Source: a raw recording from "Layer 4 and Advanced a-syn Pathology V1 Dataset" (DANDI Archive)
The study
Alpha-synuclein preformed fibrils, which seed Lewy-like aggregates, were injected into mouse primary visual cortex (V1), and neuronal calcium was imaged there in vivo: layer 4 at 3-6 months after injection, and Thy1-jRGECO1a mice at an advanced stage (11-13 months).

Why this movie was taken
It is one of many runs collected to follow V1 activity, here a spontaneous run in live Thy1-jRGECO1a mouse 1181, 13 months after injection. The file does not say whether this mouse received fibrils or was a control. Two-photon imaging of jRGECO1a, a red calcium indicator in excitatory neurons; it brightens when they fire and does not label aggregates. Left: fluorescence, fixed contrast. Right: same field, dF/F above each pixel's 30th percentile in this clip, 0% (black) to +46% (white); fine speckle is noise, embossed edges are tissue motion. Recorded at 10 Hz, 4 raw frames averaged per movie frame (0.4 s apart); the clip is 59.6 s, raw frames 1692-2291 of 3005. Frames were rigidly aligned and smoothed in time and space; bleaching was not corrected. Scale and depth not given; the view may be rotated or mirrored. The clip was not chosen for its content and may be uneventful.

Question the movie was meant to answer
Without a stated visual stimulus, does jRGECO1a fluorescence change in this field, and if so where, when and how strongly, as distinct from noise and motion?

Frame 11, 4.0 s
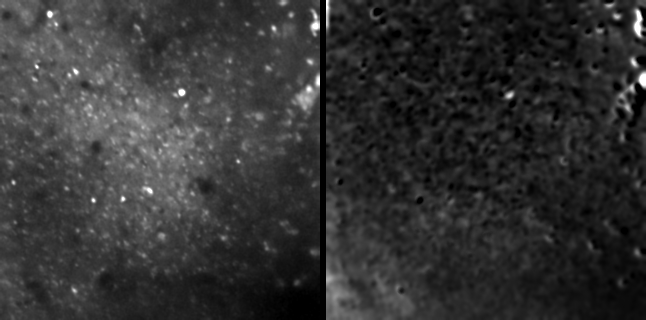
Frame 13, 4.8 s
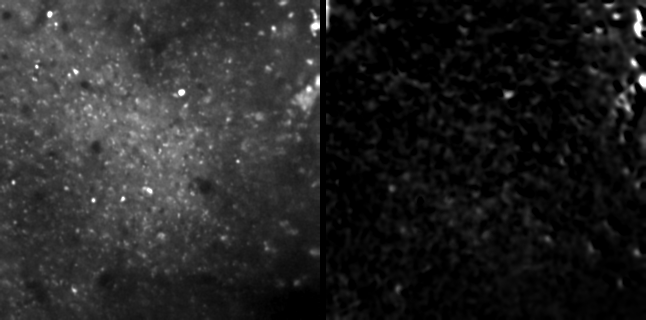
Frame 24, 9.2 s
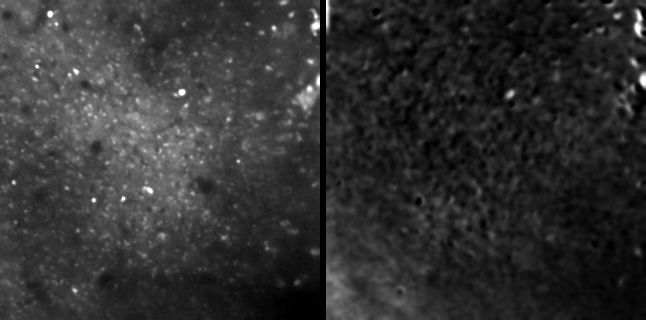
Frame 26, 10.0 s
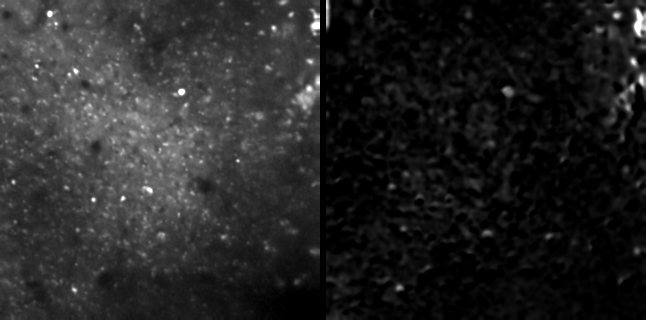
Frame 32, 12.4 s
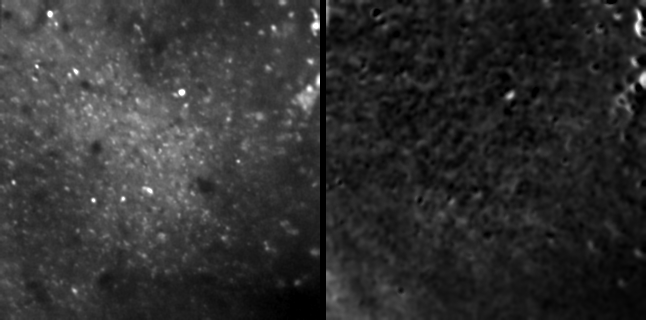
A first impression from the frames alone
Nine brief shared neuropil glows with nearly the same spatial layout. Frames show smooth brightenings peaking near 4.0, 9.2, 12.4, 26.0, 32.8, 38.8, 42.8, 50.8 and 56.0 s, each gaining most in the same corner. The darkest part of the field, along the neighbouring lower margin, gains less than that corner, so division by a low baseline does not explain the layout. Puncta contrast falls near some glows and holds in others, so movement does not account for all of them. Inference: shared input to dendrites and axons, a repeated tilt in depth, or stray light that varies across the field. Stray light deserves testing because it would add counts even where there is no indicator.

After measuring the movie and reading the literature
Brief irregular flashes shared across mouse visual cortex
In both spontaneous recordings examined from one mouse (nine large flashes in each minute-long clip), but in neither of two other mice, a patch of visual cortex brightens for less than about half a second at irregular times and with nearly the same layout, most likely from nerve cells firing together, although the cause was not tested and a third mouse has similarly sharp but regularly timed flashes during visual stimulation.

What could not be tested comes first. There is no z-stack, electrical record, behaviour, light log or injection group, so the cause is open; and each clip is only 60 s of a longer run.

What is seen is clear. In one corner of this V1 field, nine of nine named brightenings are real, 12.6-20.3% high against 2.6% for the next bump. Their maps correlate at 0.77-0.97. In the whole-field mean they are 2.7-6.2% and the weakest hardly stands apart. They recur irregularly, every 3-14 s. The same mouse's other spontaneous run has nine more of similar form and layout; neither spontaneous run of two other mice has any.

Movement in depth is the serious rival. Corner puncta lose contrast at all nine main events, four of them clearly, and the corner recurs in a field that does not match. But frames in which the second run's corner puncta lose 33% of their contrast show -4.5 counts of glow, against +60 at events. Movement accompanies some events with varying sign; the glow has one sign. A gain change is excluded because bright puncta do not scale. Slow stray light would not make a left-right gradient along scanned lines (inference).

Calcium is therefore favoured, about four to one. The decay fits a time constant of 0.16 s, within the range of published Thy1-jRGECO1a mice (half-decay 110-180 ms) and unlike viral expression (390 ms). The averaging hides anything finer, and six of nine main events prefer an even shorter constant by a small margin.

Which synchronous activity is it? The nearest report I opened describes brief epileptiform events at 0.1-0.5 Hz in some GCaMP6 mice, and fibril-seeded cortex can be hyperreactive. A check made after first writing speaks against leaning on that likeness: during gratings, mouse 1167 has 15 large peaks with no intermediate ones, seven of them as narrow, but regularly every 4 s, as stimulus responses would be. Size and brevity therefore do not mark pathology. Only irregular timing without a stated stimulus separates these events, and arousal, movement-linked input, anaesthesia bursts or an unlogged visual event could give it.

The first reader's observation stands; 'shared input to dendrites and axons' is partly supported, and the decay and motion tests now favour it over tilt and light. What is new is small: irregular brief flashes in two runs of one mouse. Unaveraged 10 Hz data from all runs, by injection group, with LFP or pupil, would decide.

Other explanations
- Depth displacement or tilt (about 0.15). For: same image corner in two non-matching fields; very short; corner punctum contrast falls in 9 of 9 main events (4 of 9 beyond 2 SD); both-sign local residuals (1.6% of pixels up, 1.0% down); slight undershoot after several events. Against: the motion-without-glow frames above; coarse map of those frames against event map r = -0.06 and 0.02; in rec_16238559 corner punctum contrast changes sign between events (-17% to +8%, 28 puncta) while the glow does not. Those motion frames may be a different kind of movement, so this rival is not excluded.
- Interictal-like discharge (about 0.2, within calcium). For: rate, brevity, corner amplitude gap, irregular recurrence. Against: mouse 1167's regularly timed flashes during gratings have similar size, brevity and gap, so these features are not specific; whole-field gap is weak in main; no LFP.
- Ordinary spontaneous synchrony or unlogged visual input (about 0.6, within calcium). No behaviour, state or light record.
- Stray light (about 0.02). A slow flash cannot give the same left-right gradient along every scanned line in nine events (optics, inference). Dark gaps gain 0.82 of their ring, against 0.77 and 0.74 for baseline: by itself ambiguous, near what stray light or out-of-focus light would add.
- Laser or detector gain (below 0.02): puncta would scale; they do not.
- Noise, bleaching, low divisor: excluded.

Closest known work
- PMC5604087 (opened, passages), nearest: epileptiform events in some GCaMP6 transgenic mice; large, brief, about 0.1-0.5 Hz, a separate cluster in prominence versus width, also seen in a two-photon field mean. Same: rate, brevity, size. Differs: green indicator, other genotypes, LFP proof, typically absent from visual cortex, 0/2 in GP4.3 Thy1-GCaMP6s. Left as new: only the description of irregular brief flashes in V1 of one Thy1-jRGECO1a mouse at 13 months.
- PMC8643497 (opened, passages): striatal fibrils at 9 months; more spontaneous activity and whisking-linked synchrony in somatosensory cortex. Differs: cellular correlations, no difference when stationary, other area; here injection unknown.
- PMC6181368 (opened, passages): Thy1-jRGECO1a in V1; 110-180 ms half-decay; lysosomal accumulation. My search for epilepsy terms returned no passage.
- PMC4846379 (opened, passages): AAV-jRGECO1a 390 ms; weakly responsive lysosomal puncta.
- PMC7318612 (opened, passages): axial motion imitates activity.
- PMC5550430, PMC5223162 (not opened, titles and abstracts): induced interictal events in mouse V1.

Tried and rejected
- My first submission said grating runs show only broader, graded rises without a separate brief class. Wrong for mouse 1167: I had used corner boxes for this mouse and whole fields for the others. With the same 16-tile measure it has 15 large peaks, 7 of them narrow, and none of 3-8%. The epileptiform probability was lowered from 0.4 to 0.2.
- First took the missing tail as evidence against calcium, using AAV kinetics; dropped after the Thy1 values and the fit.
- Field matching of the two spontaneous runs: 0.075, no better than flipped controls 0.062-0.077; main's own first and last thirds 0.99.
- Microscope-fixed layout: other mice's maps correlate weakly with main's (partial -0.35 to 0.40); this does not exclude a headplate tilt in this mouse.
- Local slope of gain on baseline (0.10 in corner, about 0 elsewhere) and dark gaps: not decisive.
- Processing: averaging and 1-2-1 smoothing widen the events and hide their true duration and any spread; rigid alignment moves pixels and cannot add 10-17% over a region. The right panel's baseline was not used. The excerpt is 60 s of about 300 s, so rate in the full run is unknown.
- Checks stopped on code errors and were rerun.

